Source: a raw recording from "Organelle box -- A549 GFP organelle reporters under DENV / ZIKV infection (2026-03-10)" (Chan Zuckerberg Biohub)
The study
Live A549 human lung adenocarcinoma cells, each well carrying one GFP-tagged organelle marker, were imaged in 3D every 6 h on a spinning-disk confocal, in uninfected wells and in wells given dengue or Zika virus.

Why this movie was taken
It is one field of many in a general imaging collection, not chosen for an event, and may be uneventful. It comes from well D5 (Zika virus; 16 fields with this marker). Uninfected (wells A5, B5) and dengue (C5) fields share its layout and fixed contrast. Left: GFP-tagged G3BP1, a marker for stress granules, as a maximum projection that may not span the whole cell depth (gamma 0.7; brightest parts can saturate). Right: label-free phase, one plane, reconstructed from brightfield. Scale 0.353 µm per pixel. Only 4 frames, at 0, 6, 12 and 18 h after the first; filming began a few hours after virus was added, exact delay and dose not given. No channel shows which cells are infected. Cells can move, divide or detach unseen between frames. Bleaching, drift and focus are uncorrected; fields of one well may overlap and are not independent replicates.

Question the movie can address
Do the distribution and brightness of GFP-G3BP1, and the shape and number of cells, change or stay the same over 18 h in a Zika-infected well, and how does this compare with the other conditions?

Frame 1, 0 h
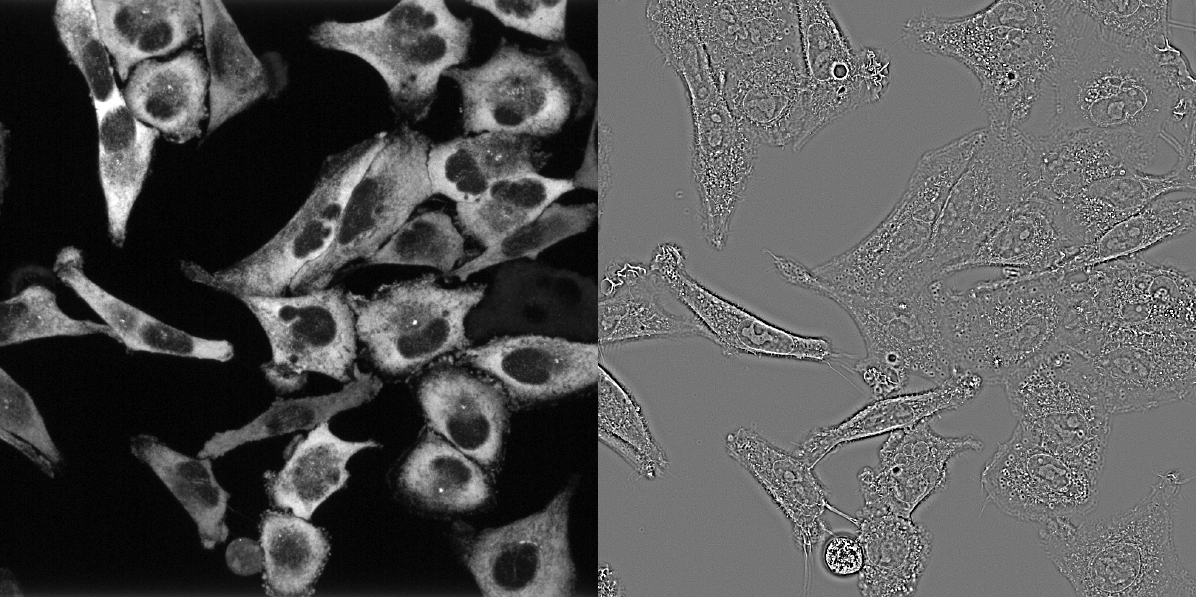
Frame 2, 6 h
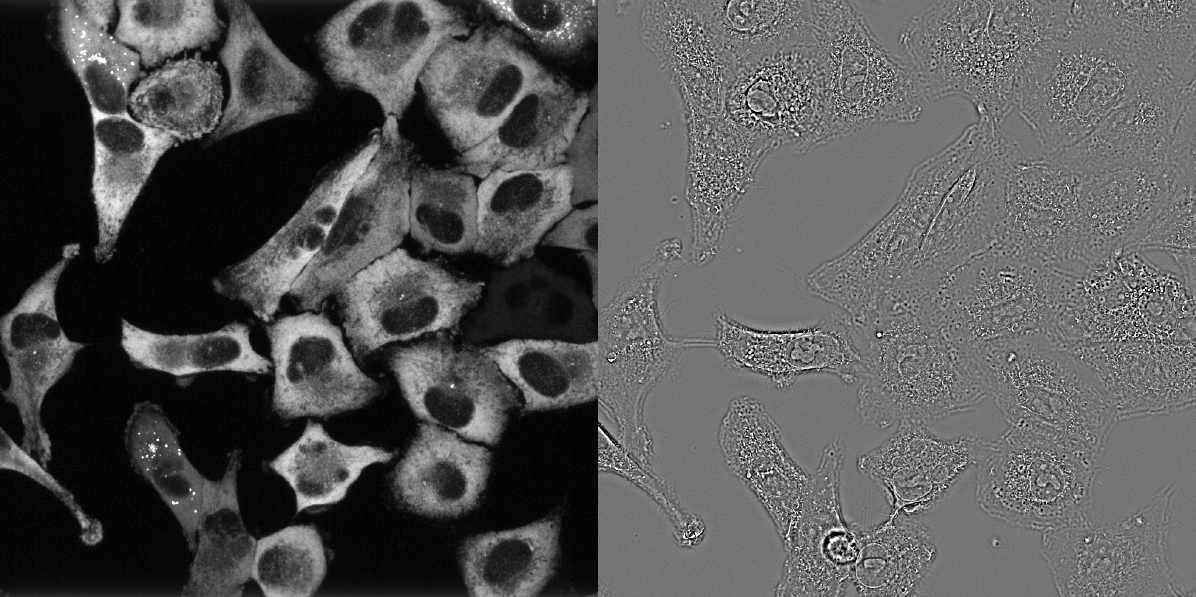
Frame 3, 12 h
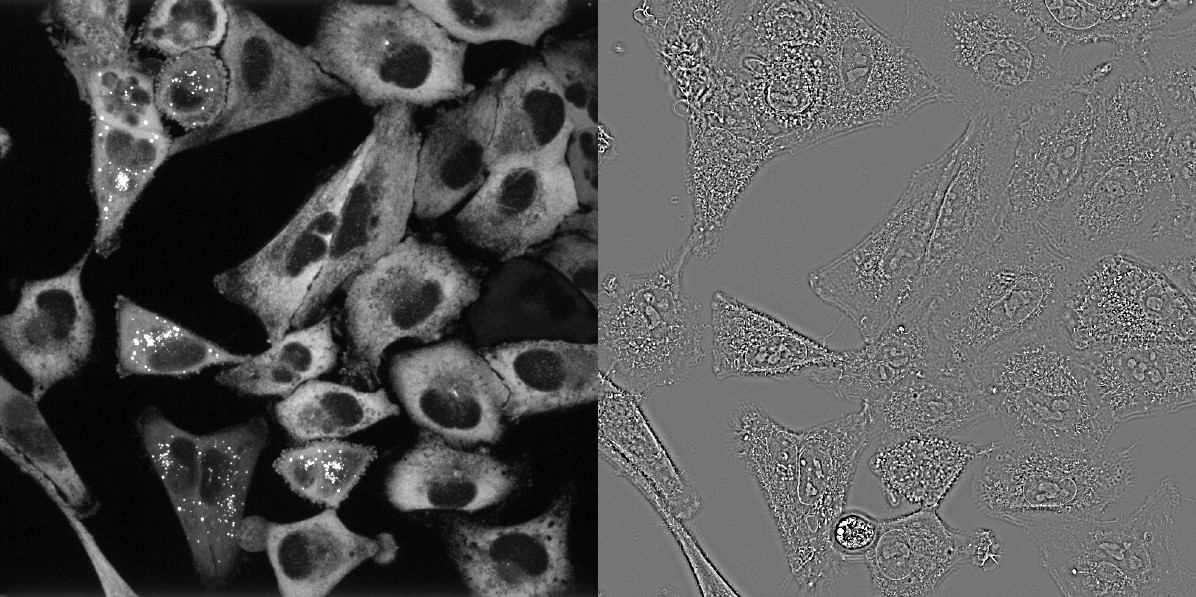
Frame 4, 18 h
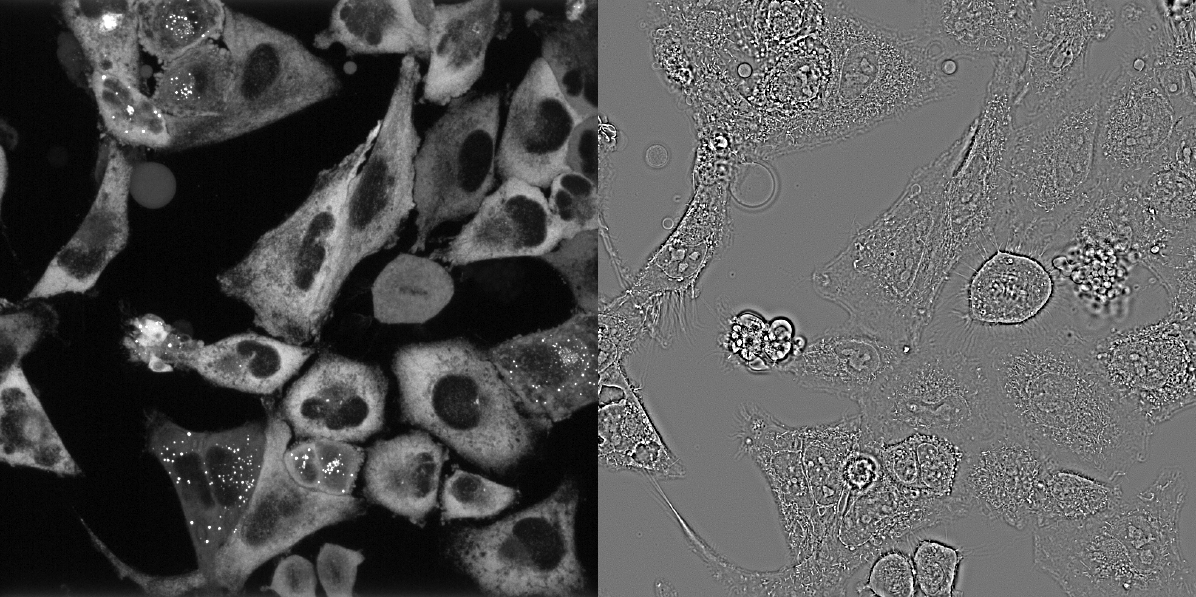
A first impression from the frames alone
Granule-bearing cells appear to lose the nuclear exclusion of G3BP1. Seen: in the star-shaped cell at 0 and 6 h the nuclear region is darker than the cytoplasm. At 12 and 18 h, when it holds bright granules, its diffuse cytoplasm has dimmed and the nuclear areas are nearly as bright, set off mainly by a thin outline. Diffuse neighbours keep crisp dark nuclei. The granular cells at upper left look similarly flattened in contrast. Known: in other work, RNase L activation degrades cytoplasmic mRNA and sends some mRNA-binding proteins, such as PABP, into the nucleus. Inference: freed G3BP1 may enter the nucleus, or the nuclear barrier may be leaking, so the nuclear-to-cytoplasmic ratio could help separate RNase L bodies from classic stress granules. Shrinkage could also stack cytoplasm over the nucleus in a maximum projection and give the same look.

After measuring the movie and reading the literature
Granule-bearing cells: cytoplasm dims, nucleus mostly does not
In 10 of 11 followed cells from a Zika-exposed well, the G3BP1 protein spread through the cytoplasm dimmed as bright granules appeared, so the nucleus stood out less, but a real movement of the protein into the nucleus was not shown.

Nuclear entry of G3BP1, the idea behind this observation, is not shown. It needs single optical planes, and this is a maximum projection; RNase L or PKR knockouts, an envelope stain and an infection marker are also absent. The one available test, nuclear brightness before and after granules appear, is mixed: up in 6 of 11 cells, down in 5 (p=0.28). With randomly shifted points the change is x1.12, with an interval of 0.94-1.33.

What is seen is a fading cytoplasm. G3BP1 is normally cytoplasmic, so nuclei look like dark holes. In 10 of 11 cells followed through granule formation in three fields, diffuse cytoplasmic signal fell, to a median of 0.54. The nuclear/cytoplasmic ratio rose in 9 of 11, from 0.10 to 0.23, while 12 diffuse cells stayed at 0.11. Shifting the points or subtracting a haze floor does not remove this. Whole-field bleaching or display scaling would have altered the diffuse cells too. Exclusion is reduced, not lost.

The star-shaped cell is the extreme, about 0.4-0.6 at 18 h, with nuclear outlines supported by phase. It also shrank to 0.77 of its area, and part of its earlier 'nucleus' is a zone between nuclear lobes. The other two named examples lost nuclear signal. Of 4 cells in ZIKV_14, only 2 showed the ratio rise.

Could projection create it? The loss of cytoplasmic signal is unlikely to be only projection, since neighbours are stable and it occurs without consistent change in cell area. Nuclear rises could be projection: footprint does not predict them (rho -0.31, p=0.36), which removes my earlier contraction explanation, but cell height is unmeasured. In favour of some entry, dimmer overlying cytoplasm should have lowered the nuclear value, and it did not on average.

Neither uninfected field opened, one from each control well, has comparable granular cells. The dengue field is too thin. All Zika cells are from one well, points were hand-placed, not blind, and infection of each cell is unknown, so the claim covers these 11 cells only.

The record has no paper. The nearest result opened, PMC9651596, already reports RNase L-dependent nuclear accumulation of G3BP1 in A549 after poly(I:C). In Zika-infected Huh7, fractionation found no shift. What remains new is a live before/after record in Zika-exposed cells, dominated by cytoplasmic loss. RNase L bodies are an inference from granule appearance; stress granules that draw in cytoplasmic G3BP1 would fit as well.

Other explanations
1. Projection or haze adding cytoplasm over the nucleus. An earlier impression that the rising cells had contracted was wrong: hand-outlined area did not correlate with N change (rho -0.31, p=0.36, n=11), and E, LL, o2a and o2b kept x0.92-1.03 of their area while N rose x1.5-2.0; the star cell did shrink to x0.77. Footprint is not thickness, so a change in height or focal position is not excluded. About 0.4 for the N rises.
2. PKR-type stress granules, with diffuse G3BP1 drawn into them and no nuclear entry. Explains the loss of C and the mixed N. Not excluded; about 0.35.
3. Leaky nuclear envelope or dying cell. For: 1 converted cell (E) is fragmented at 18 h. Against: nuclear edges remain and N/C was 0.12-0.29 just after conversion in all 11. About 0.1; no leak test exists here.
4. Misread regions: in the star cell at 0-6 h a mottled zone between nuclear lobes was taken as nucleus. True in part. Similar lobed nuclei and paler juxtanuclear zones occur in uninfected cells, so it need not be a viral compartment.
5. Bleaching, focus or display scaling of the whole field: rejected as the main cause, as 12 diffuse cells in the same films did not change ratio.

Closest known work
Nearest: PMC9651596 (opened). In A549, poly(I:C) moves many RNA-binding proteins, G3BP1 by name (Figs 1E,F, S1 by text and caption), into the nucleus in an RNase L-dependent way, with N/C measured in cells with RNase L bodies; PABPC1 likewise in dengue and SARS-CoV-2. Same: cell line, protein, granule-positive cells, N/C. Differs: fixed immunofluorescence; no Zika in the passages read; no before/after in one cell.
What is left as new: a live before/after record in Zika-exposed cells, in which loss of cytoplasmic signal, not nuclear gain, dominates.
PMC7008361 (opened): RNase L bodies versus stress granules; nuclear PABPC a hallmark.
PMC10830107 (opened): A549 make RNase L bodies on dsRNA; 10% of ZIKV-infected cells had stress granules at 24 h.
PMC6613768 (opened): ZIKV-infected Huh7 fractionation, no G3BP1 shift; counts against entry, though bulk and another cell type.
PMC13288479 (opened): ZIKV replication vesicles cluster beside the nucleus in A549.
PMC8177694 (abstract only): RNase L blocks mRNA export.

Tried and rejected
First ROI pass had misplaced points, re-placed and overlaid in a check. Automatic area failed because cells touch; hand outlines replaced it and overturned the contraction idea. Nuclear gain weakened without snapping to minima (x1.12, interval includes 1). Background floor does not explain the ratio. Reading the juxtanuclear zone as a viral compartment was dropped after seeing similar zones in uninfected cells. One view call failed on a wrong folder name. All five extra movies were used.

